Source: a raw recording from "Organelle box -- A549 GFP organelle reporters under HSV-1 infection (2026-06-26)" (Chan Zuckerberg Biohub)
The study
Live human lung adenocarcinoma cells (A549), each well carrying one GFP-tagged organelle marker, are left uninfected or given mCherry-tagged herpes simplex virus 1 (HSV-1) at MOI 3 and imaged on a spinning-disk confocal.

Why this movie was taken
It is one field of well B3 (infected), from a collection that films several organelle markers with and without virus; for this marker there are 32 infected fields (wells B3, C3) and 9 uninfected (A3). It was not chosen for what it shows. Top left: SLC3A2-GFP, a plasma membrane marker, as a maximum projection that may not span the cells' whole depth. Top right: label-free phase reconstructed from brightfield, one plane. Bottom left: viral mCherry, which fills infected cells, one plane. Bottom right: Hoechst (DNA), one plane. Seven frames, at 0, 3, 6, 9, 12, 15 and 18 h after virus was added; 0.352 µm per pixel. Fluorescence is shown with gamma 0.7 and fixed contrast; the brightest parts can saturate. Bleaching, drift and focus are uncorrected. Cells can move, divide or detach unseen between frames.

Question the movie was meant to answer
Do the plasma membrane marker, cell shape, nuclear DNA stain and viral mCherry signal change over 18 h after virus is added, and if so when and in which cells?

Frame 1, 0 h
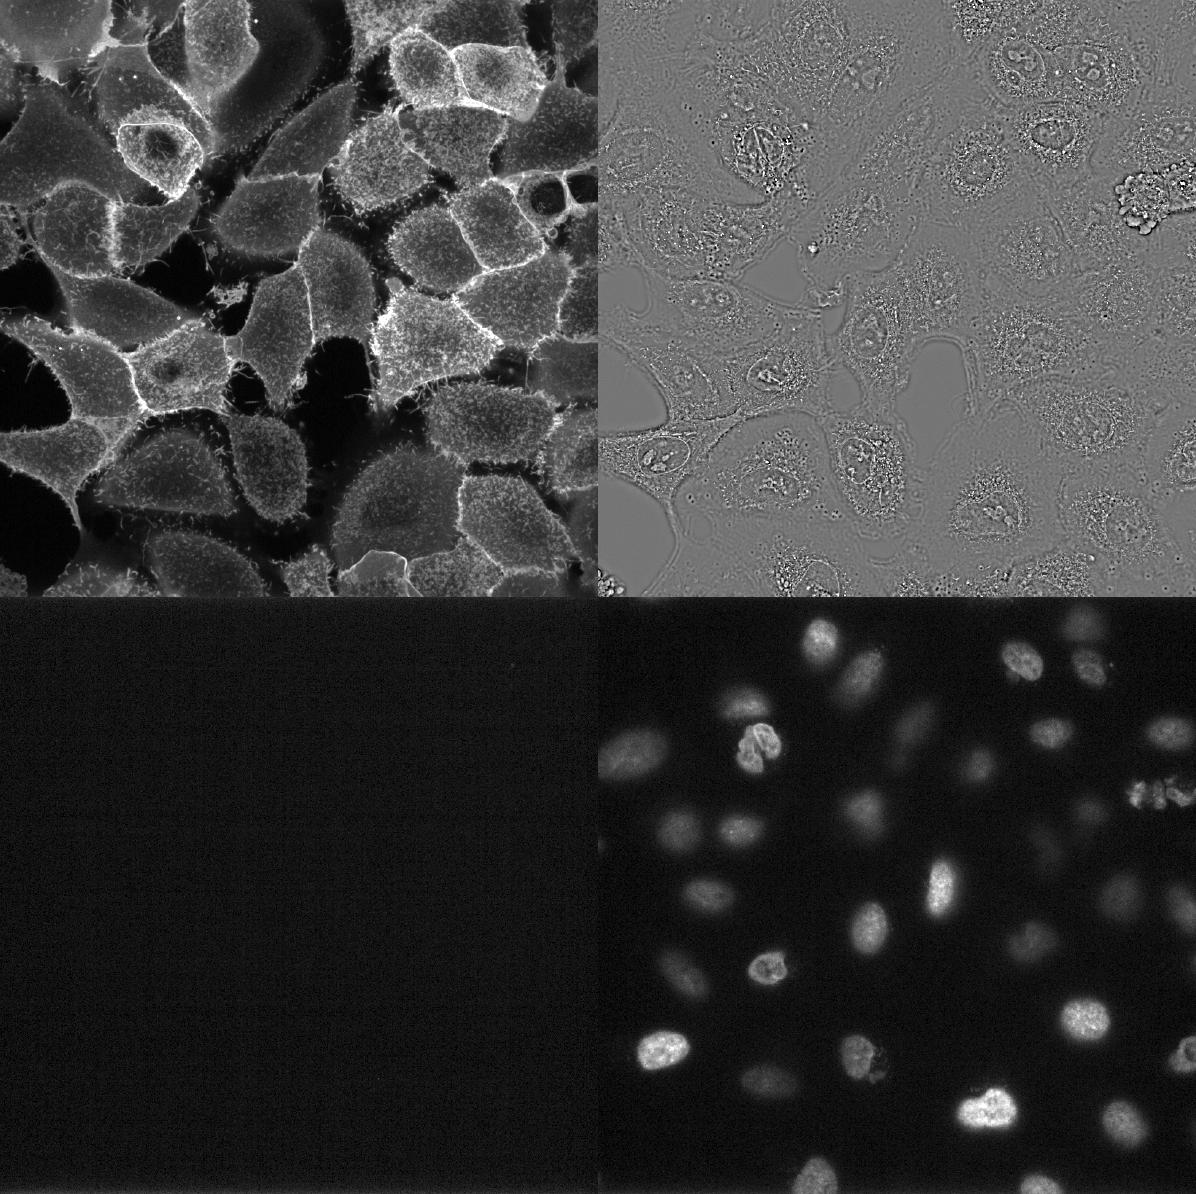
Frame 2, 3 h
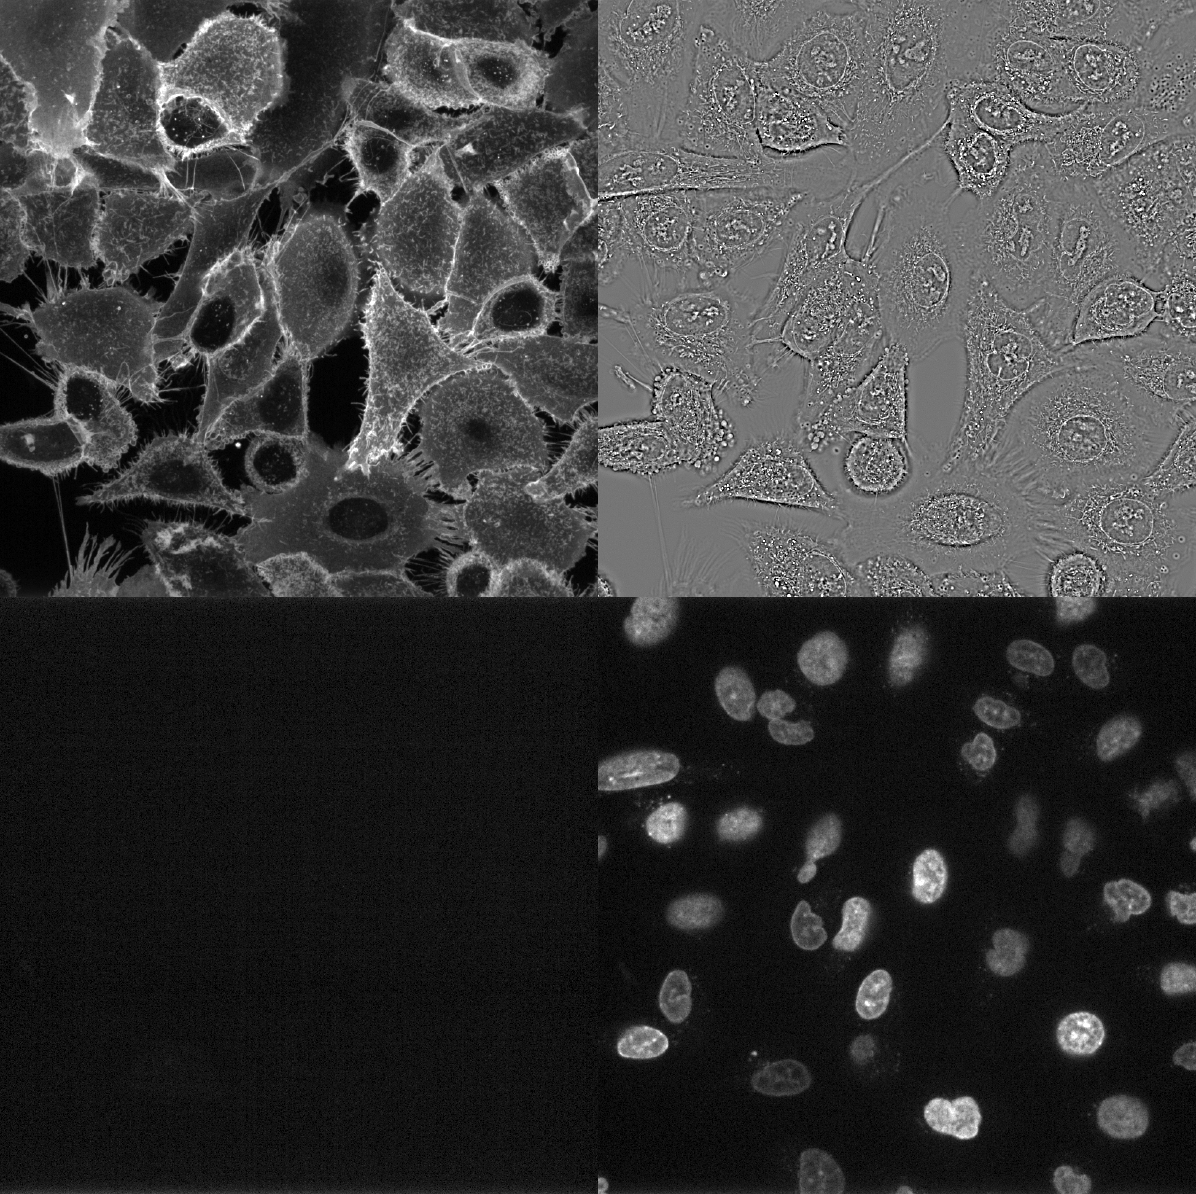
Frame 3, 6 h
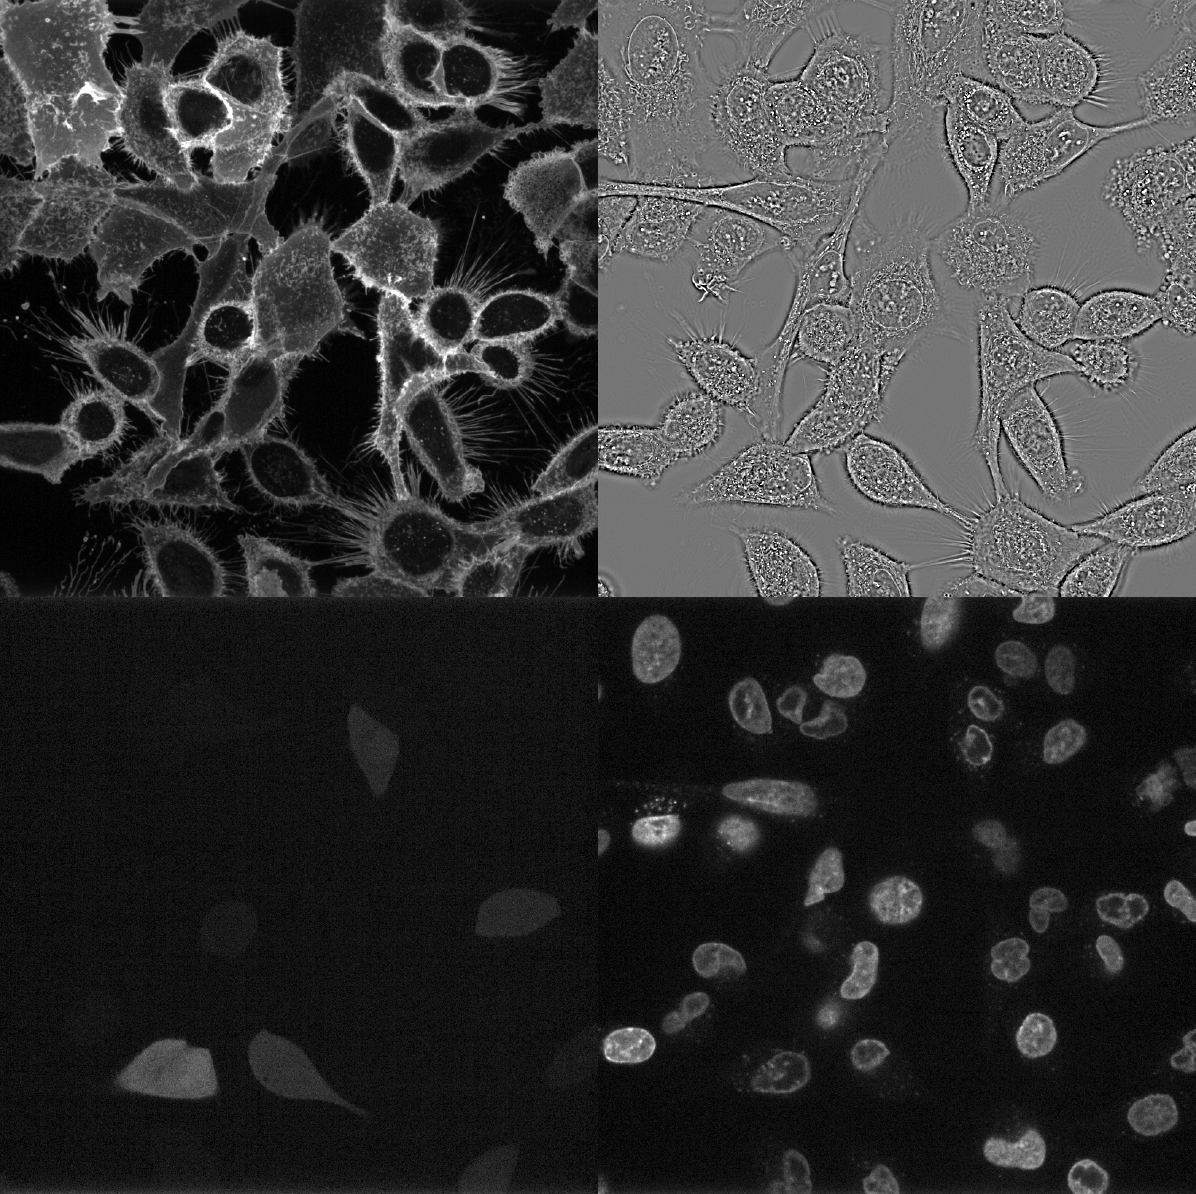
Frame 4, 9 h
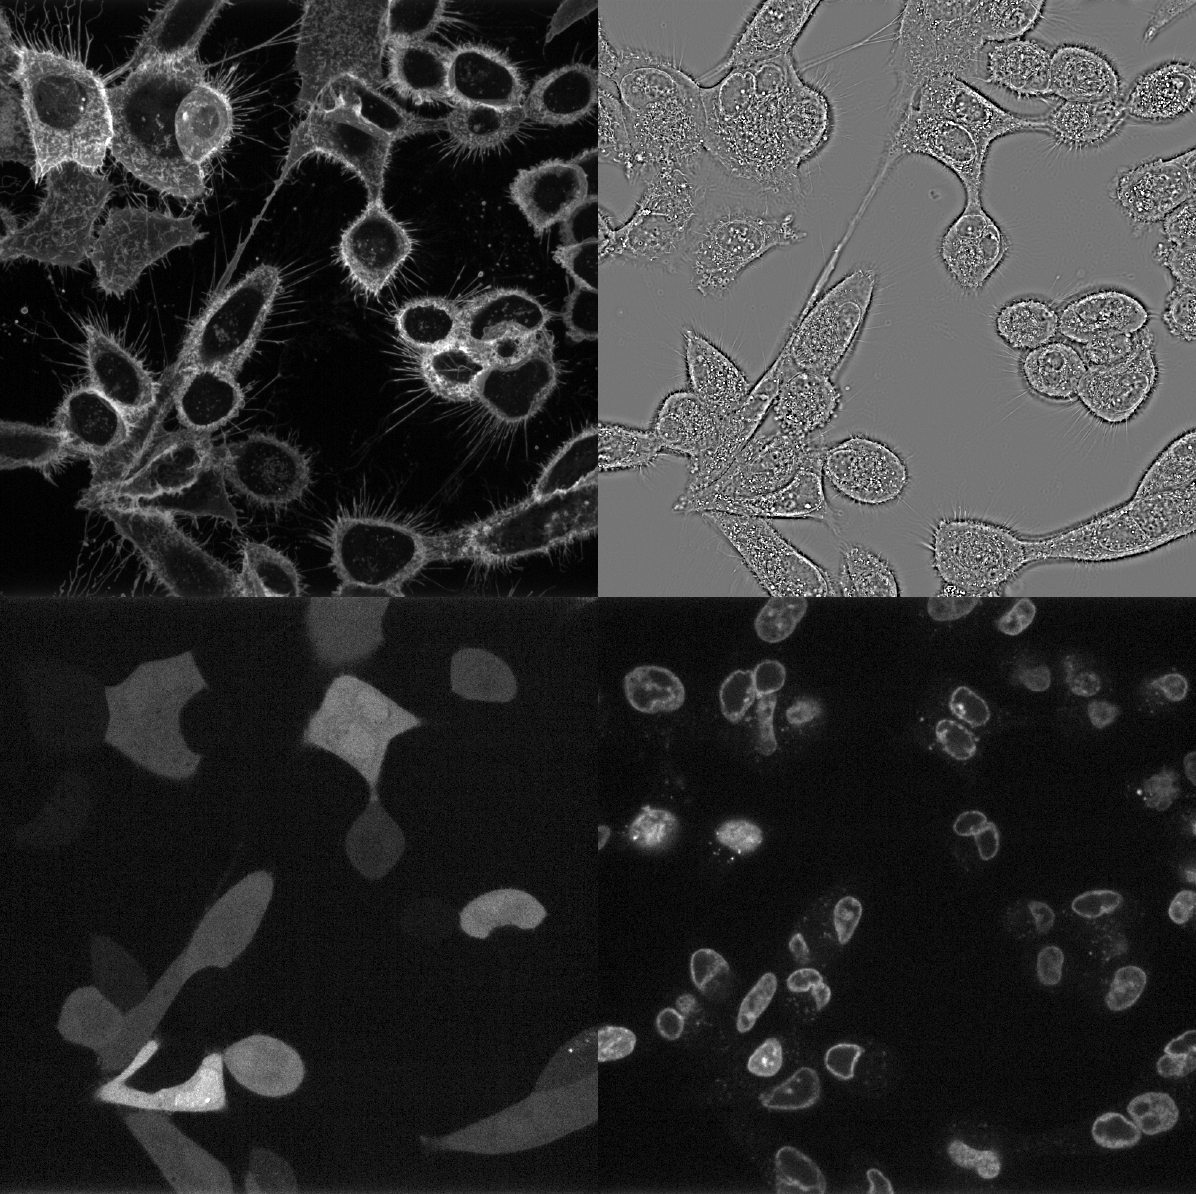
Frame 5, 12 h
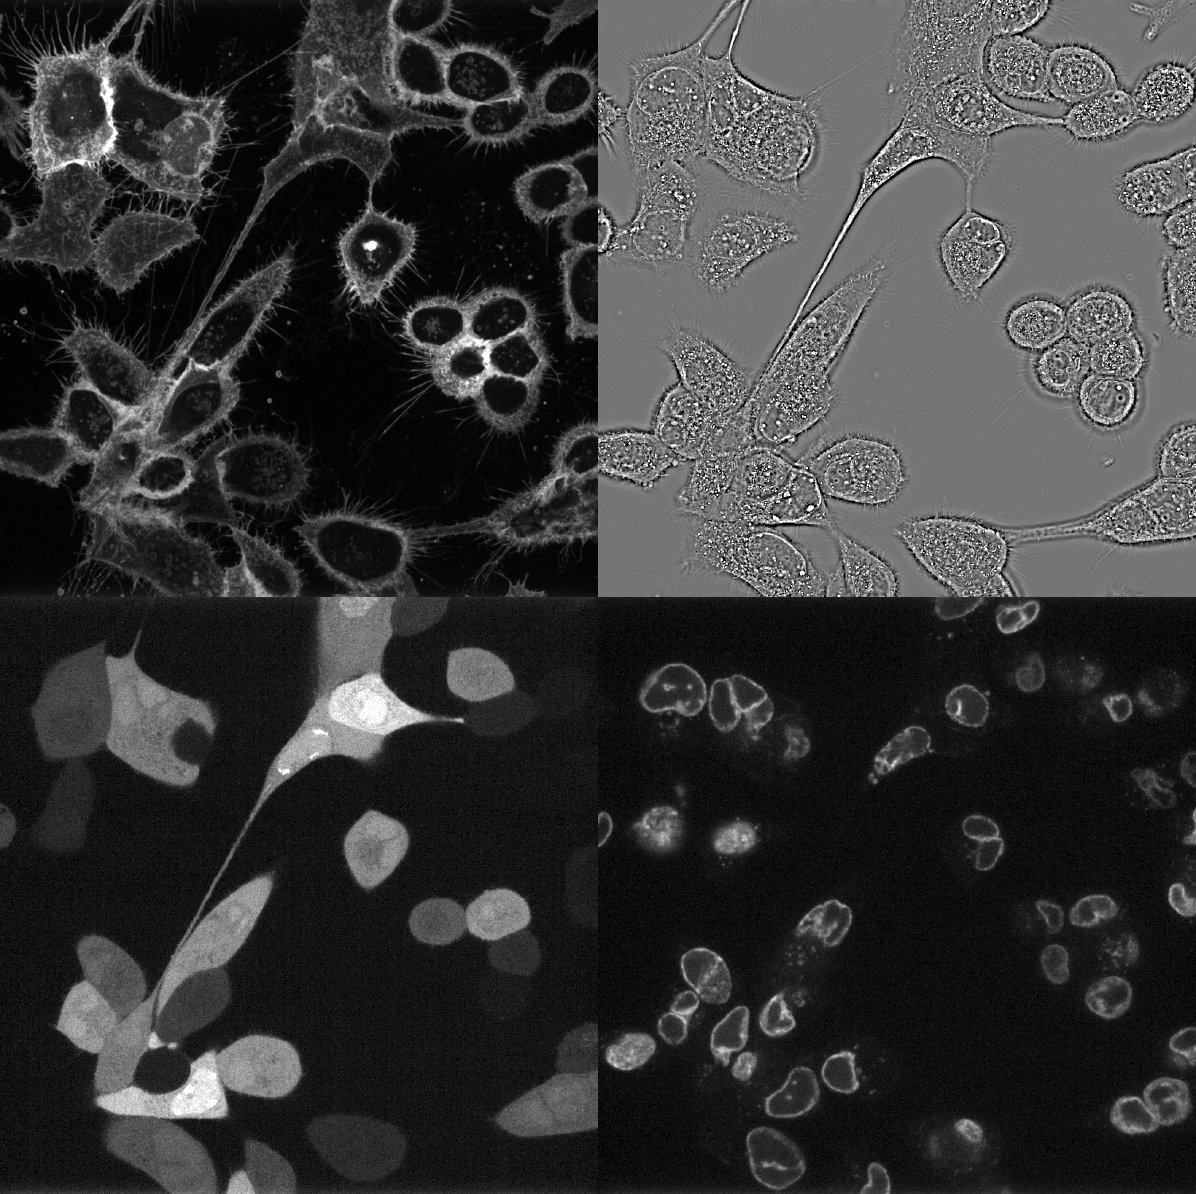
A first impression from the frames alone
Cells retract hours before their viral reporter is detectable. Edges withdraw and leave SLC3A2-lined strands by 3 h, when only one cell is at the mCherry detection limit. At 9 h most of the right-hand cluster is compact but lacks clear mCherry, and several of its cells become positive at 12–15 h. Meanwhile the earliest bright cell had barely changed shape at 6 h. Uninfected fields spread instead. Retraction therefore follows the infected well but does not track reporter level cell by cell. Entry signalling, tegument proteins, early gene expression below detection, soluble factors or the inoculum itself could cause it.

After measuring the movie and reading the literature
Some cells contract before viral marker shows
In four filmed fields given herpes virus, 36 of 84 lung cells whose red viral marker was not yet visible at 6 h had already contracted, but the marker later appeared in every cell measured at 18 h and some of the dark contracted cells already had infected-looking nuclei, so a dark cell here should not be taken as an uninfected one.

HSV-1 makes cells round up; the question is whether here they do so before they express the virus. What cannot be settled comes first: with no inactivated-virus or mock-inoculum arm, cause is untested.

The observation holds. In the main field GFP covers 0.92 of the area at 0 h, 0.93 at 3 h, 0.76 at 6 h and 0.59 at 9 h, so the sheet pulls back at 3-9 h and only single cells have contracted at 3 h. mCherry is marginal in one cell at 3 h. The right-hand cluster is compact at 9 h with one bright and one faint cell, and the rest turn on by 18 h. Three more infected fields, over two wells, agree, and two uninfected fields spread. Of mCherry-negative cells, 28/103 at 3 h and 36/84 at 6 h are contracted by a height proxy, against 2/36 and 1/43 uninfected; at 6 h 12/24 positive cells are. Of 19 linked cells contracted and dark at 3 h, 10 are still dark 3 h later.

Is the contracted dark cell uninfected? Mostly unlikely: dark nuclei go from 84/108 at 6 h to 22/102 at 9 h and 0/87 at 18 h. Replicating HSV-1 pushes chromatin to the nuclear edge (PMC6832731). That sign is present in 16/36 contracted dark cells at 6 h, 9/48 flat dark cells, and 0/16 uninfected cells of like height. On shuffled crops I called definite rings in 6/24, 1/24 and 0/20 uninfected, with 9/12 in mCherry-positive cells.

Much speaks for caution. Most contracted dark cells (20/36; 18/24 by eye) lack the sign. Definite rings do not separate contracted from flat cells (p 0.10). The field-by-field difference is significant only in the main movie. Many uninfected nuclei are out of focus, which lowers their ratio. Neither ring nor contraction significantly predicts mCherry in the next frame (p 0.07-0.51). Projection depth and focus could therefore have made part of both proxies, but not the loss of covered ground. Thus, infection ahead of contraction is indicated in a minority and inferred in the rest; an effect of incoming virions or of the inoculum remains possible.

No paper comes with the record. Rounding is classical, and its separation from a fluorescent reporter is known in the other direction (PMC10317221). What is left is a per-cell count in these four fields. Its main use is a warning: mCherry-negative does not mean uninfected.

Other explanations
(a) Incoming virion effect (entry signalling, tegument proteins) before viral transcription: about 0.17. For: starts by 3 h, not ordered by reporter at 6 h, and 20/36 contracted dark cells have no raised ratio. Against: only 28/103 are contracted at 3 h, not all, and it goes with the nuclear sign overall. Needs UV-inactivated virus; cannot be run. (b) Inoculum, soluble bystander factor or well/density effect: about 0.14. For: one uninfected well, mock inoculum not stated, infected fields began denser (coverage 0.69-0.92 against 0.62-0.63). Against: both infected wells agree and contraction tends to go with the nuclear sign. Needs mock supernatant; cannot be run. (c) Artefact of focus or projection for the retraction itself: about 0.03. Lost coverage at thresholds 12, 20 and 30, phase halos and spikes on bare ground do not depend on the projection top. It could, however, have produced part of the tall and rim measures. (d) Bleaching or display threshold: negligible, since uninfected fields gain area under the same display.

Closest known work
Nearest opened: PMC10317221 (passages): cell rounding and loss of contacts as classical HSV-1 cytopathic effect; a VP22-null GFP virus leaves all cells GFP+ at 20 h without rounding. Same: reporter and rounding come apart. Differs: opposite direction, fibroblasts, late. PMC6249643 (opened, passages): HSV-1-GFP in HeLa at MOI 10, cytopathic effect from 8-10 h; no per-cell order of shape and reporter in the passages read. PMC6832731 (opened, passages): chromatin margination concurrent with enlarged replication compartments, about 4 hpi in Vero, after 7.5 hpi in B cells; no cell shape. PMC6570482 (opened, passages): onset of ICP4-YFP varies between cells at MOI 2; shape not analysed in the passages read. PMC13431605 (opened, passages): US3 and F-actin, up at 6 h, down at 12-24 h; a possible mechanism only. PMC5671993 (abstract only): onset varies by more than 3 h. PMC5425256 (abstract only): vaccinia contraction from 2 h. PMC2832691 (abstract only): binding without entry changes host expression. Left as new: only the per-cell count of contraction ahead of this mCherry in SLC3A2-GFP A549 cells.

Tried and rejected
Net area lost by 3 h: absent in main (0.92 to 0.93); clear only in B3_12. Tall cut-off 0.45: 12-54% of uninfected cells pass, so 0.3 used; tested at 0.25-0.4. Sub-threshold mCherry in contracted cells: no difference, and at 3 h the uninfected mean is higher (18.4 v 17.7), so offsets vary between movies. Ring as predictor of next-frame mCherry: not significant. The three 'positive' nuclei at 3 h in C3_12 are small objects, 0/3 tall, not relied on. Scoring by eye was by one scorer on shuffled crops, after having seen some of the same nuclei, so only partly blind.

